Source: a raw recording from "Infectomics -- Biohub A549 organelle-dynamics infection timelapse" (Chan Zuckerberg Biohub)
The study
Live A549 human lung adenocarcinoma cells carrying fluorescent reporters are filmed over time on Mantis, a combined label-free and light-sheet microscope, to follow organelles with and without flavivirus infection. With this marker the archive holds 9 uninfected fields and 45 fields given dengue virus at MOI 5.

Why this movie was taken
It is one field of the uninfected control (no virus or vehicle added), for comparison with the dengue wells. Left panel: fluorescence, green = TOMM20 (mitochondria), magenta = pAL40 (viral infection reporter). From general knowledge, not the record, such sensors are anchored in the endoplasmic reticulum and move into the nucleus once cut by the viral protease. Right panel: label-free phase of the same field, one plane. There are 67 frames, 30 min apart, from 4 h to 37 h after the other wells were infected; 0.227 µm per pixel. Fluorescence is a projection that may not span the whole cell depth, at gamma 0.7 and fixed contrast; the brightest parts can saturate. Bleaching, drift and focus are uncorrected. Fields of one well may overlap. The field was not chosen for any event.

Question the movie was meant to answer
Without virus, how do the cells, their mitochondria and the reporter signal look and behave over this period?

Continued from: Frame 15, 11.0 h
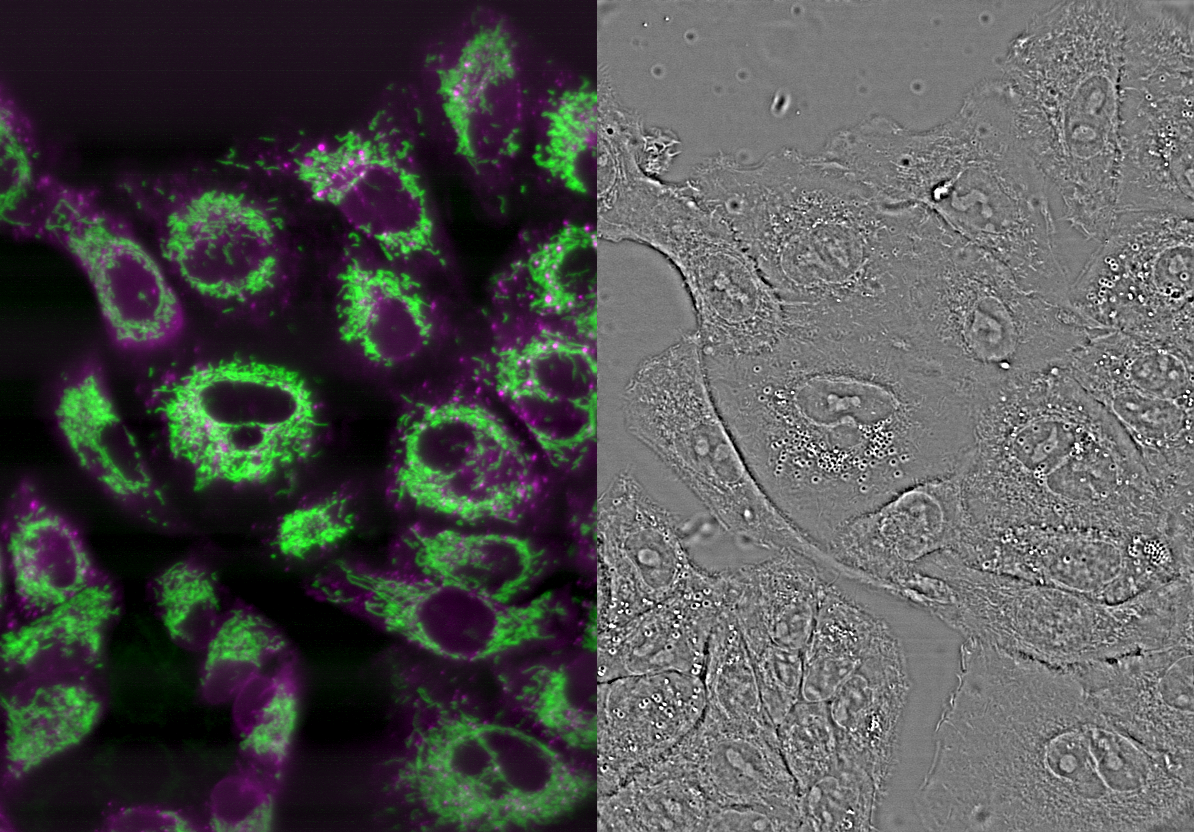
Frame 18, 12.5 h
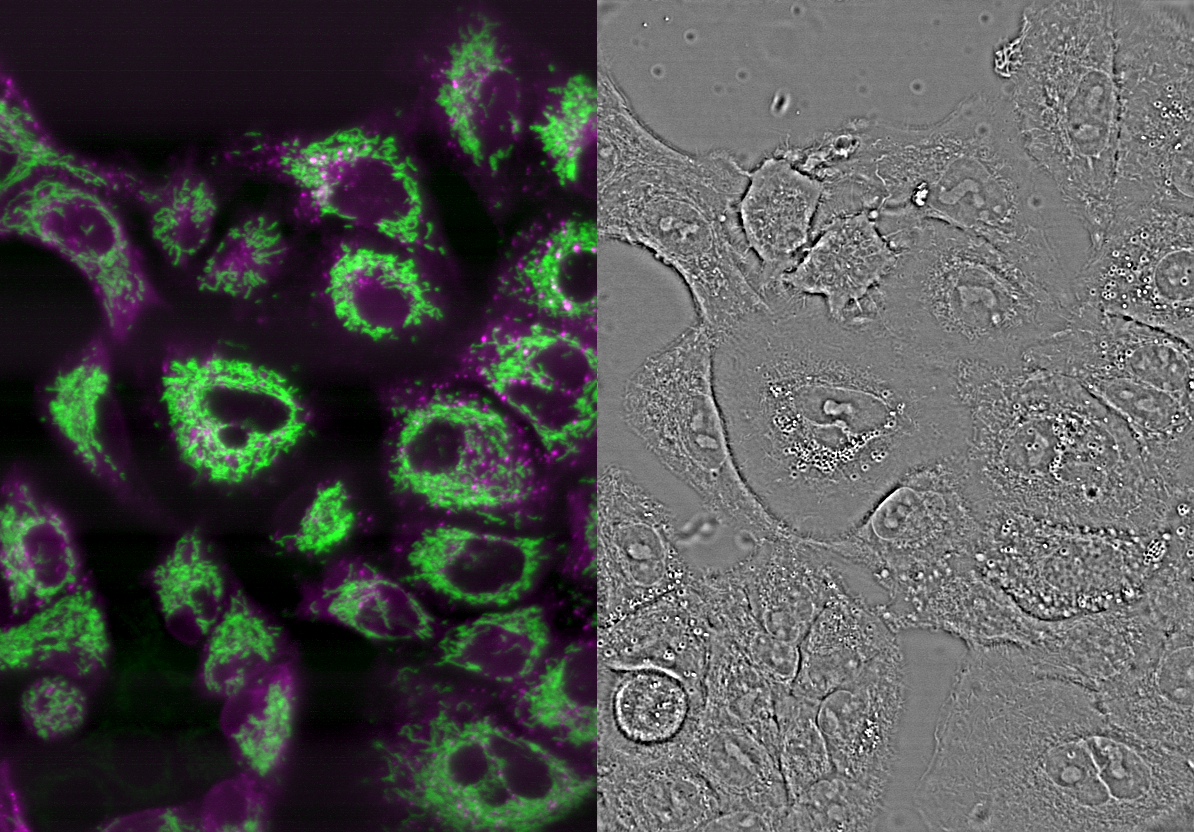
Division continues here without virus. In the upper island, the cell beside the puncta-rich one is still flat at 11.5 h. By 12 h it is a ball tethered by retraction fibres, with short mitochondria around a mitochondria-poor centre, and by 12.5 h it is two ruffled daughters carrying curled, partly radiating mitochondria.

A second cell, at the margin of the main island, draws in its mitochondria-bearing process and thickens at 11.5 h, then splits by 12 h. Its daughters have already respread, with mitochondria lengthening around nuclear gaps. pAL40 puncta are denser in one daughter, again suggesting partition by position.

A droplet-rich cell in the lower-left island rounds by 12 h, scatters its mitochondria and remains spherical, probably in mitosis, though cleavage is not yet seen.

Retraction fibres presumably guide respreading. The large cell with two nuclear profiles stays in interphase, drawing its droplets closer around them. pAL40 shows no clear new nuclear accumulation.

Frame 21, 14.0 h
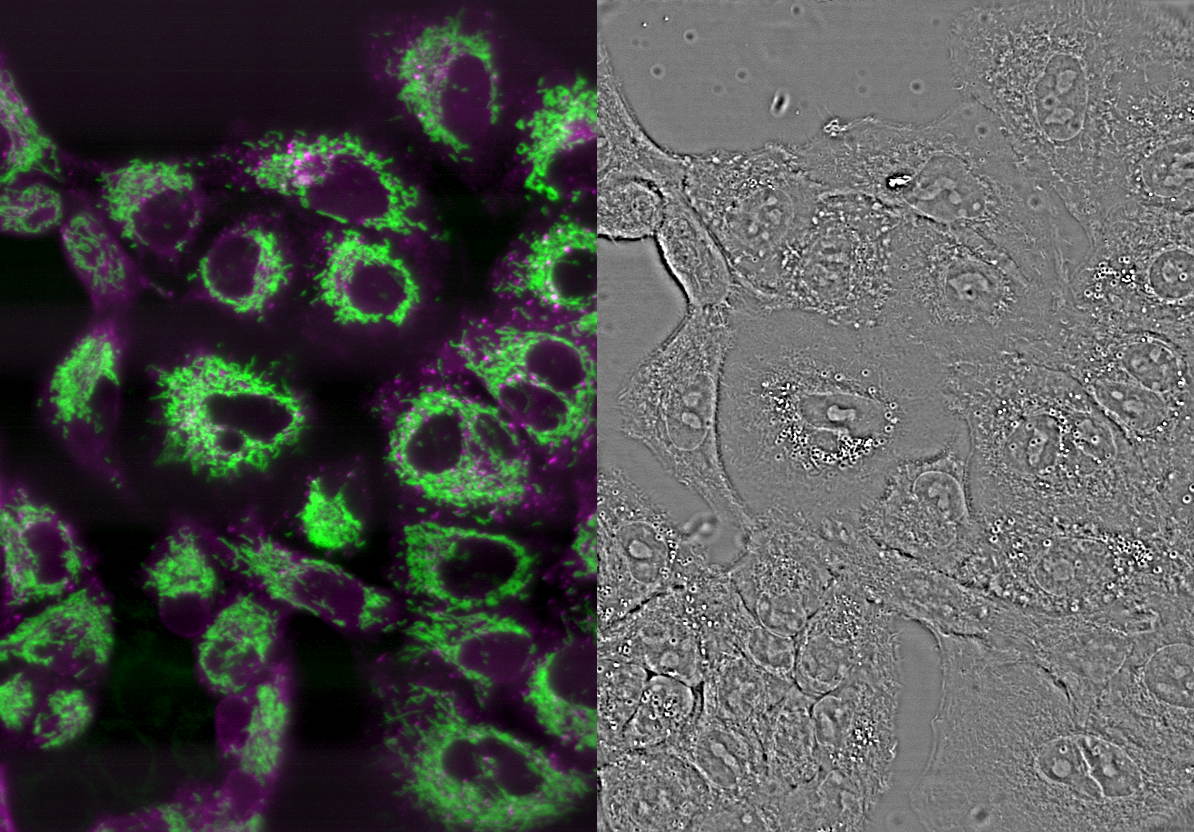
Division continues without arrest, and the droplet-rich round cell proves to have been mitotic: it cleaves by 13 h, and by 14 h its compact daughters have reformed nuclei, with mitochondria gathering beside them. The arched cell at the upper-left gap is still flat at 13 h. It is rounded on retraction fibres with scattered, short mitochondria at 13.5 h and two daughters by 14 h, one round and one elongated along the old bridge.

The upper-island daughters replace their ruffles with a fringe of refractile vesicles at 13 h, possibly macropinosomes from collapsing ruffles or small blebs, then flatten as the fringe fades. Their mitochondria shift from radiating, curled pieces to networks around clear nuclei. pAL40 haze over these nuclei is only about 0.3 to 0.4 of the cytoplasm, lower than over the mother's nucleus (about 0.6) before it rounded, so mitotic exit has not loaded them with reporter. The large droplet-rich interphase cell's nuclear profiles stay darker still.

The upper-right cell stops ruffling and spreads toward its neighbour, further narrowing the gap. Below the main island, a recently formed daughter, probably, stretches out and aligns its mitochondria lengthwise.

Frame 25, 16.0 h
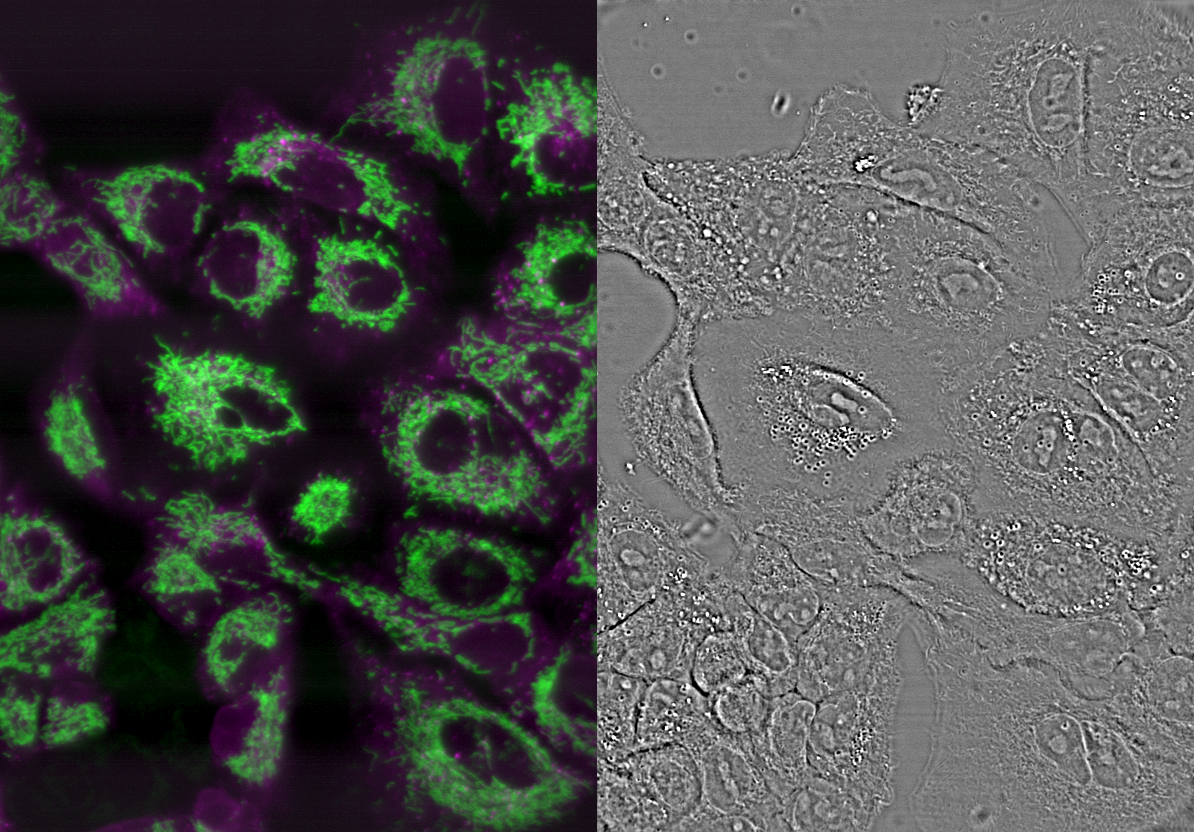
Two more cells in the lower-left island complete mitosis, and both lie where TOMM20 and pAL40 are barely detectable, so this population probably includes cells expressing little or no reporter. One is rounded at 15 h and splitting by 15.5 h; the other is flat at 15 h, a ball at 15.5 h and two small daughters by 16 h. Fluorescence alone would miss both divisions, and such cells could not report infection.

The paired daughters by the upper-left gap have flattened and hold long, curled mitochondria around their nuclei. pAL40 haze persists over the upper-island daughters' nuclei more than three hours after cleavage, without clear increase, while the droplet-rich cell's nuclear profiles remain dark.

That large cell gradually becomes lopsided: mitochondria thin along one side and mass opposite, droplets shift and its nuclear gap becomes pointed. Microtubule-based repositioning is likely, but the trigger is unclear. The puncta-rich cell pushes its lamella into the upper gap, whereas the stretched cell below the main island draws its mitochondria back toward neighbours.

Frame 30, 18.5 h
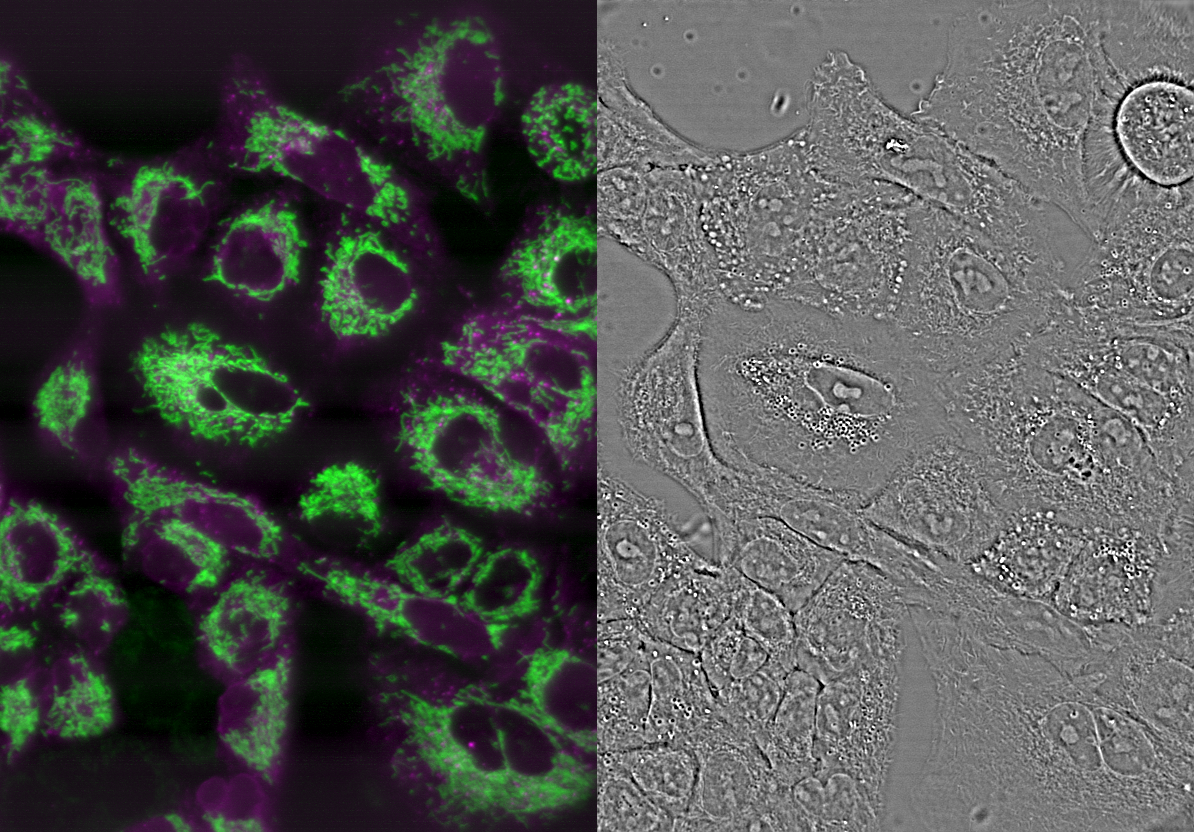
Division continues without virus, and this interval shows one mitosis in full. The droplet-rich cell below the main island is flat at 16.5 h, a ball with short, scattered mitochondria at 17 h and two round daughters by 17.5 h. By 18.5 h they have flattened, each with mitochondria ringing a reformed nucleus, and both inherited refractile droplets. Their nuclei show little pAL40 haze, so nuclei that re-form after mitosis can stay nearly clear of reporter.

A lower-left cell rounds and divides on the same schedule. A cell at the left-hand border is flat at 16 h, rounded on retraction fibres at 16.5 h and respread by 17.5 h, probably another division only partly in view. The upper-right cell is still flat at 18 h but a ball on retraction fibres at 18.5 h, its mitochondria in short pieces, probably in mitosis.

In the large droplet-rich interphase cell, mitochondria outline a small nuclear profile beside the main one, suggesting a lobed nucleus or unequal nuclei. The puncta-rich cell narrows its protrusion to a point, while the small cell below the main island spreads its compact mitochondria into a one-sided cap.

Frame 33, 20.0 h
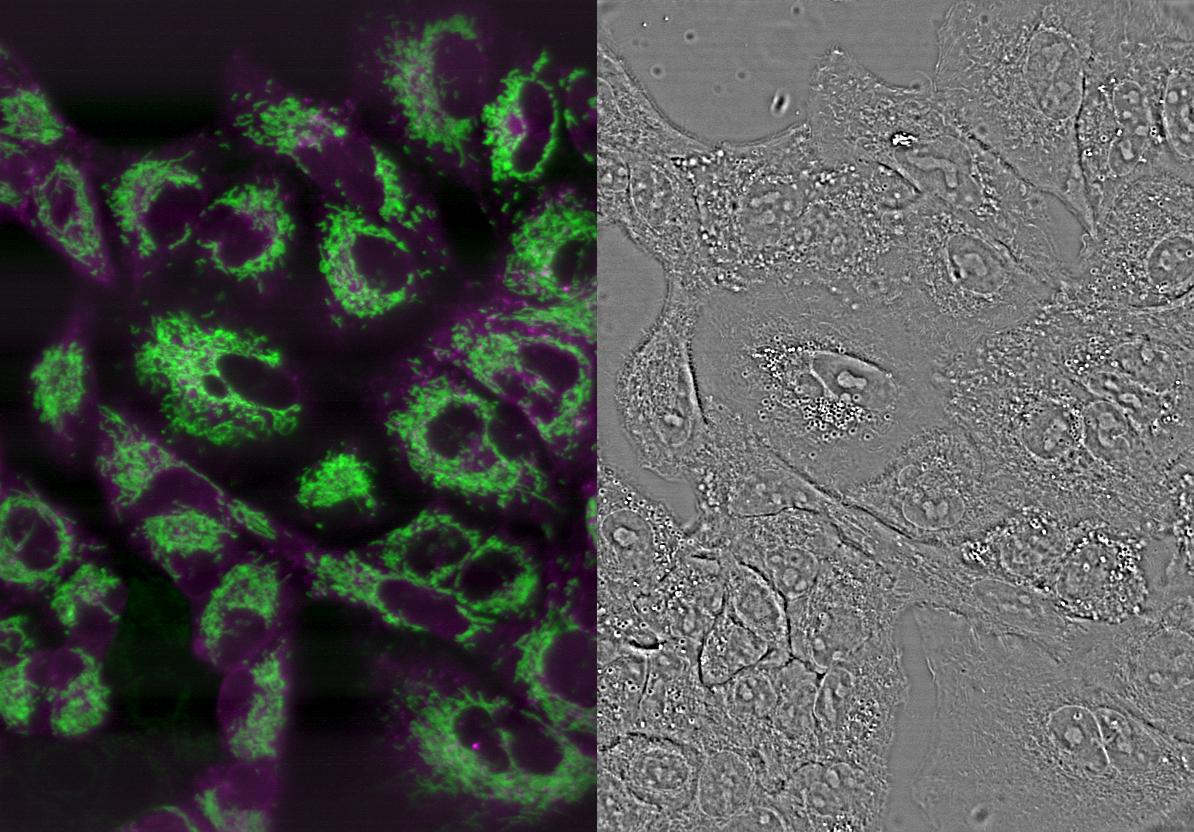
The upper-right round cell was indeed in mitosis. It has already cleaved by 19 h, and the daughter fully in view wears a ring of short, curled mitochondria around its re-forming nucleus. By 19.5 h this daughter has spread and elongated, with some mitochondria strung into a thin tail. By 20 h longer tubules border its nucleus, and pAL40 gathers mainly beside the nucleus among mitochondria, perhaps in the ER or Golgi region, with only faint haze over it. This again suggests that division need not leave strong nuclear reporter.

The large droplet-rich cell keeps polarising without dividing. Its mitochondria withdraw from the far end of the main nucleus by 19 h, and most stay massed around the small nuclear profile. That profile persists as a smooth, mitochondria-free circle, so a nuclear lobe or micronucleus remains plausible.

At the upper front, a ruffled, refractile tuft appears at 19.5 h and is gone by 20 h, consistent with continuing brief protrusion and collapse. Refractile vesicles around the upper-island daughters become less conspicuous.

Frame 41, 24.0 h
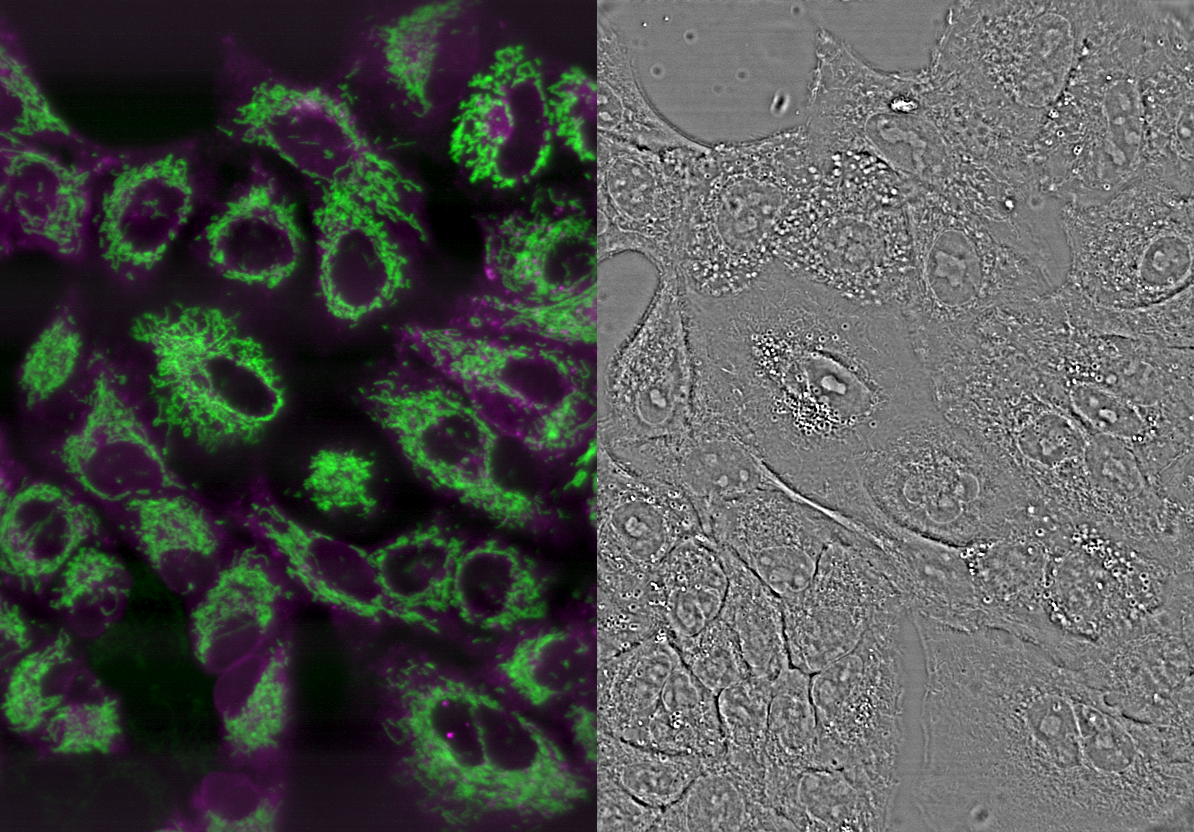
Crowding and redistribution dominate now, though division continues at the field margin. A cell at the right-hand border, beside a flat binucleate cell, is spread at 21.5 h and a ball on retraction fibres with short mitochondria at 22 h. By 22.5 h a respread daughter with a re-formed nucleus lies there, and a second mitochondrial mass below it by 23.5 h is probably its sister.

The two upper-island daughters, eight to eleven hours past cleavage, shift their mitochondria from one-sided crescents at 20.5 h to nearly closed rings around their nuclei by 22 h, and their right-hand neighbour follows. Microtubule transport probably does this as the cells lose a dominant polarity, though nuclear repositioning could contribute. Their refractile vesicles return in force.

The large droplet-rich cell re-covers the bare end of its nucleus, starting as a thin rim by 22 h. Mitochondria also close over its small circular gap by about 22 h, yet phase still shows a smooth outline beside the nucleus, so the body persists beneath them.

Spreading cells have closed most of the left-hand gap. Bright pAL40 puncta have fallen to under half their 14 h number while the diffuse signal drops far less; turnover or bleaching could do this. No cell clearly gains nuclear signal.

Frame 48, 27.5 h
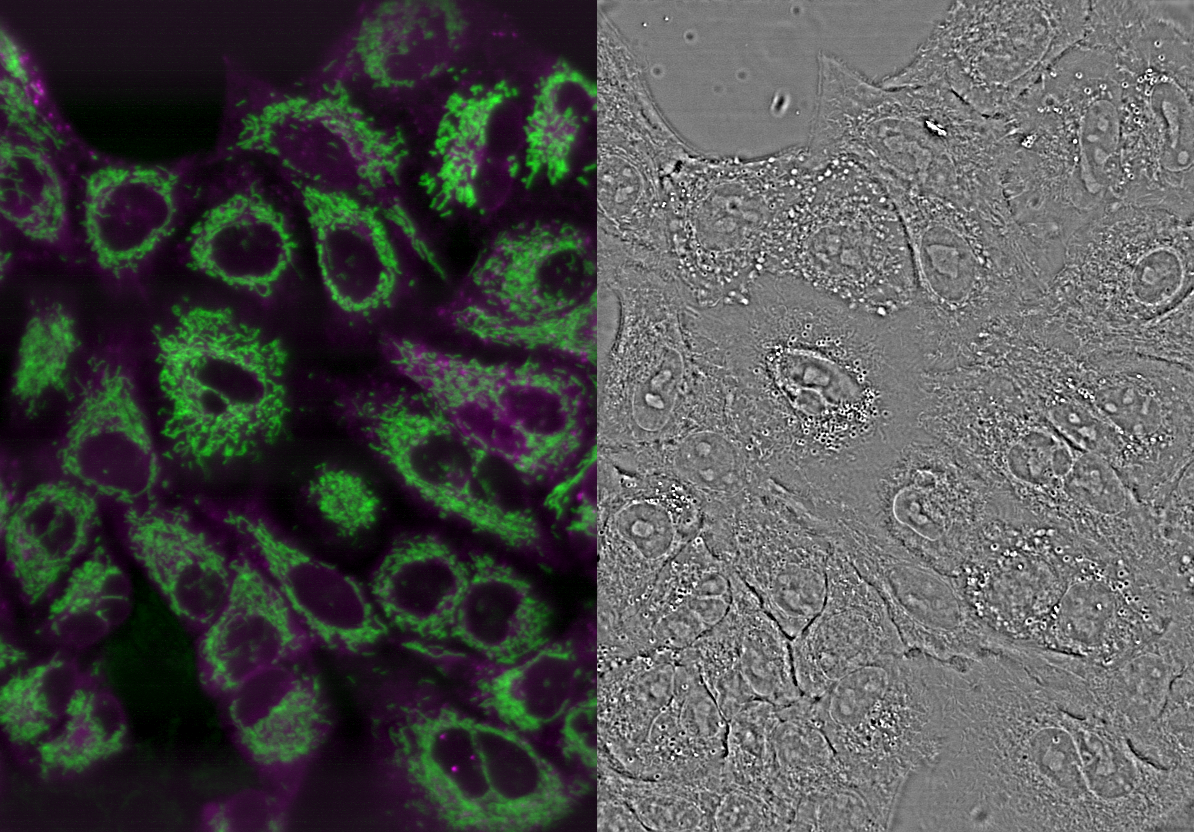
One more cell divides while its neighbours mainly rearrange their interiors. At the bottom of the lower-left island, among cells with barely any reporter, a cell is flat at 25 h, a ball at 25.5 h, and by 26 h respread tissue with a fresh cleft beside a re-formed nucleus lies there. It almost certainly divided within an hour, one daughter partly out of view, and TOMM20 shows nothing of it.

The large droplet-rich cell turns its one-sided mitochondrial mass into a radial halo: by 26 h tubules surround both ends of its nucleus, by 27.5 h they radiate evenly, and its droplets now ring the nucleus too. A reorganised microtubule array could do this, though nuclear rotation or shifting could contribute. Its small circular gap reopens from 26 h over a body about 5 µm wide that also excludes pAL40, consistent with a nuclear lobe or micronucleus.

The upper-right daughter does the reverse: its mitochondrial ring opens until one side of the elongated nucleus is nearly bare, and its pAL40 patch spreads along the mitochondria-rich side. Thus mitochondrial polarity is reversible without virus.

The taut ridge between the islands fades as cells there flatten, and spreading nearly seals the left-hand gap. pAL40 over two adjacent right-hand nuclei stays at roughly half the cytoplasmic level.

